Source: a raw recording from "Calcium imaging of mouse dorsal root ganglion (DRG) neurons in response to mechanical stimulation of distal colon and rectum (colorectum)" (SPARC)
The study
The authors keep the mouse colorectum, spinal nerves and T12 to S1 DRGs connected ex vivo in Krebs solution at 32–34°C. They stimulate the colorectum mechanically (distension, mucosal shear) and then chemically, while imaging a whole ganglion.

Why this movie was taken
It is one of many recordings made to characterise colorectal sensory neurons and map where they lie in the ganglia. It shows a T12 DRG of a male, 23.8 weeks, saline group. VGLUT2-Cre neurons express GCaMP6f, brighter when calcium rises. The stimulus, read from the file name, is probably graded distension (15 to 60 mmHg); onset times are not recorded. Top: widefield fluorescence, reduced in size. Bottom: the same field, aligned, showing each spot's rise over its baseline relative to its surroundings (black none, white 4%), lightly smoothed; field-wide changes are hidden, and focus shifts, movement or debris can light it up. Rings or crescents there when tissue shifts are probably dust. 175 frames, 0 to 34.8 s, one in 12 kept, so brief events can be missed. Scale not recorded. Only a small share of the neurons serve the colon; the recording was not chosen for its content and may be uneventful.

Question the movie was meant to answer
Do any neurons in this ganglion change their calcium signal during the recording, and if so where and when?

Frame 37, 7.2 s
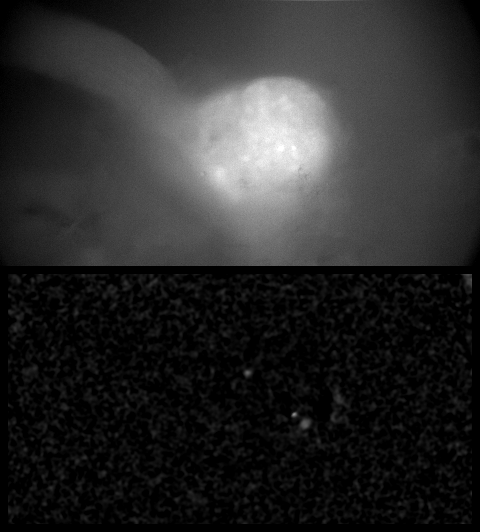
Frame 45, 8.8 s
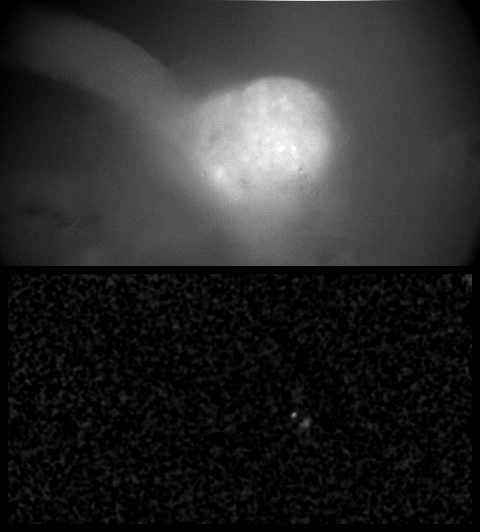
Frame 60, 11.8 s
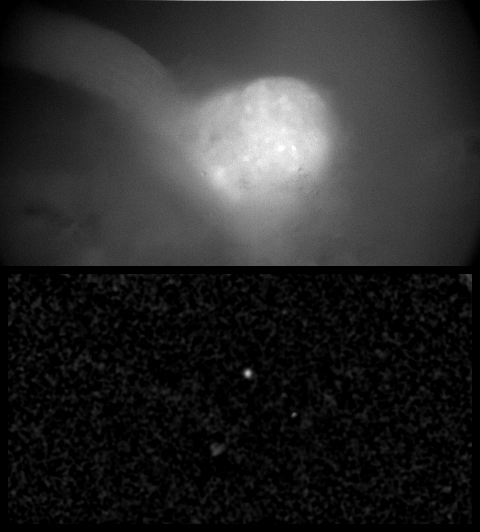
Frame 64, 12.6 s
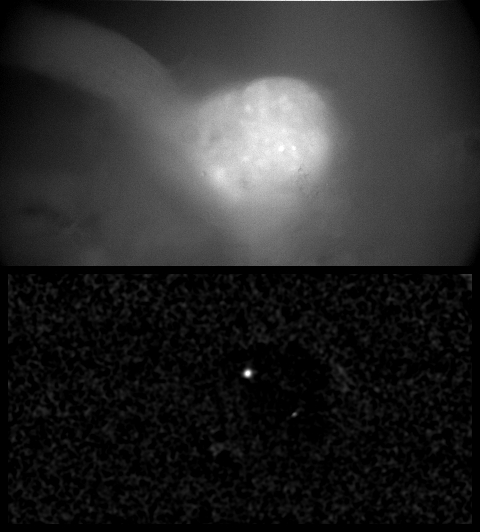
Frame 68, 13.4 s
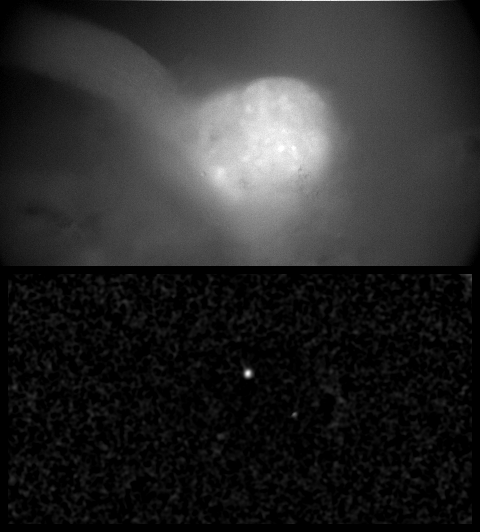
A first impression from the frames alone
The optical disturbance at the margins seems to recur about every 6 to 7 s, a possible hidden mechanical clock. Frames: bands or dark zones at the far margin show near 7.2, 12.6-13.4, 19.6-19.8, 26.0-26.2 and 32.6-33.8 s, with an additional strong one at 27.4-27.8 s. A faint haze at the nerve-side edge shows at 18.0, 20.2, 24.8, 26.8 and 31.2 s, also with several gaps near 6.5 s. The notes treated each as a passing artefact and did not test for rhythm. Inference: gut contractions pulling the nerve, distension steps or a perfusion cycle could rock the ganglion slightly. If so, the artefact could supply the missing stimulus or contraction timing. The extra events and the few cycles make the period tentative.

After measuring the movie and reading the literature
Ganglion-edge flickers probably mark four pressure steps
In one recording of a mouse sensory ganglion, faint flickers at its edges recur about every 6.5 seconds, most likely because raising and releasing pressure in the attached colon nudges the ganglion, although no pressure log exists to prove it.

What makes the edges of this ganglion flicker? The cause could not be tested directly: there is no pressure log, pump record, colon video or full-rate trace. What follows is timing evidence.

The flickers are real but faint. The far margin brightens at 13.6, 19.6, 26.2 and 27.8 s, more weakly near 7.2 s; nerve-side haze peaks at 18.2, 20.2, 24.8, 26.8 and 31.2 s, more weakly near 11.8 s. The far margin is rhythmic at 6.7-7.3 s in 10 of 10 region and clipping choices. The near margin, taken as one series, is not.

The colon here is inflated in 5-s steps at four pressures by valves under the program that runs the camera. If that rocks the ganglion, distension recordings should share the cycle and shear recordings should not. Displacement steps fold at 6.1-6.2 s in 3 of 3 other distension movies and in 0 of 2 shear movies. A freely fitted train of four pulses returned a 6.4-6.6 s period and a 4.8-5.2 s on-time in 4 of 4 distension and 0 of 2 shear movies. Varying the settings, it held in 36 of 48 distension fits and 0 of 24 shear fits, though in all four movies at once in only 4 of 12 settings.

In the main movie the fit puts steps at about 6.6-11.6, 13.2-18.2, 19.8-24.8 and 26.4-31.4 s. Haze then accompanies release, and the far crescent follows onset. That joint pattern beat 300 of 300 shuffles. The same margins of the same ganglion under shear showed neither rhythm nor pattern. Since processing was identical, it can produce the bands but is unlikely to produce their timing.

Against this: main displacement is under 0.3 pixel and its whole-model fit is not significant (p 0.94); far brightening exactly at onset is not significant without a lag; start times differ by up to 2.4 s and no common timetable fits; maps at successive steps do not resemble one another; the onset/release split was made after seeing the data. The 27.8 s event is unscheduled and may be a contraction or debris.

So the suggested clock is probably right in its distension form; gut contractions and a pump cycle are disfavoured, not excluded. It does not interpret the neurons: 4 of 8 clear onsets lie within 0.4 s of a fitted edge (p 0.09).

The cause is ordinary. PMC7991386 reports that distension shifts the ganglion by tens of microns and captions a plot of the shifts. Left as new is an estimated cycle and step times for these files: useful annotation, not new biology.

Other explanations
Spontaneous gut contractions pulling the nerve: about 6%. For: the unscheduled 27.8 s event. Against: same cycle and 5-s on-time in 4 of 4 distension movies from four mice, 0 of 2 shear. Not directly tested (no colon video).

Perfusion or pump cycle, including one aliased by keeping 1 frame in 12: about 3%. Against: the shear movie of the same ganglion has no such rhythm in displacement (p 0.48) or in either margin (p 0.62, 0.71). A cycle present only in that one recording is not excluded.

Chance or reader selection: about 5%. For: 4-5 cycles, near list not rhythmic (p 0.44), post hoc on/off split. Against: far fold robust, joint fit 0 of 300, other movies.

Processing: about 1% as source of the rhythm. Alignment, local-baseline subtraction and smoothing do make the bands, and could turn tiny shifts into bright crescents. But identical processing of the same ganglion gave no rhythm under shear, and displacement was measured on the unaligned top panel.

Drifting debris: may explain single bands such as 27.8 s, not the timing.

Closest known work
Nearest: PMC7991386 (opened, large parts). Same: preparation, device, 5-s steps; distension moves the ganglion and the shift is plotted. Differs: motion is corrected, not read as timing. Left as new: an estimated 6.4-6.6 s cycle and per-movie step times for these deposited files.
PMC6513768 (opened, passages): same four 5-s steps in L5-S1 ganglia; no timing from motion in the passages read.
PMC6305597, PMC9518861 (not opened, search abstracts): motion-artefact correction in neural imaging; stimulus times not the topic.
PMC4021129 (not opened, abstract): mouse colonic migrating motor complexes every 1-3 min, much slower than 6.5 s.

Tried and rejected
Global step-energy of edge-rich pixels: no significant near-zero-lag match between movies (best p 0.054).
One absolute timetable for all movies: fails for main (p 0.28), far margin (p 0.85) and 0702 (p 0.25), passes for 0130 and 0414; same-ganglion shear p 0.048.
Pooled far+near fold: p 0.48 over all periods, 0.11 in window.
Step-triggered spatial maps: not reproducible.
Neuron onsets locked to fitted edges: 4 of 8 within 0.4 s, p 0.09, not established; no cell visibly responds at every step.
Not runnable: full-rate traces, pressure log, pump cycle, colon video.

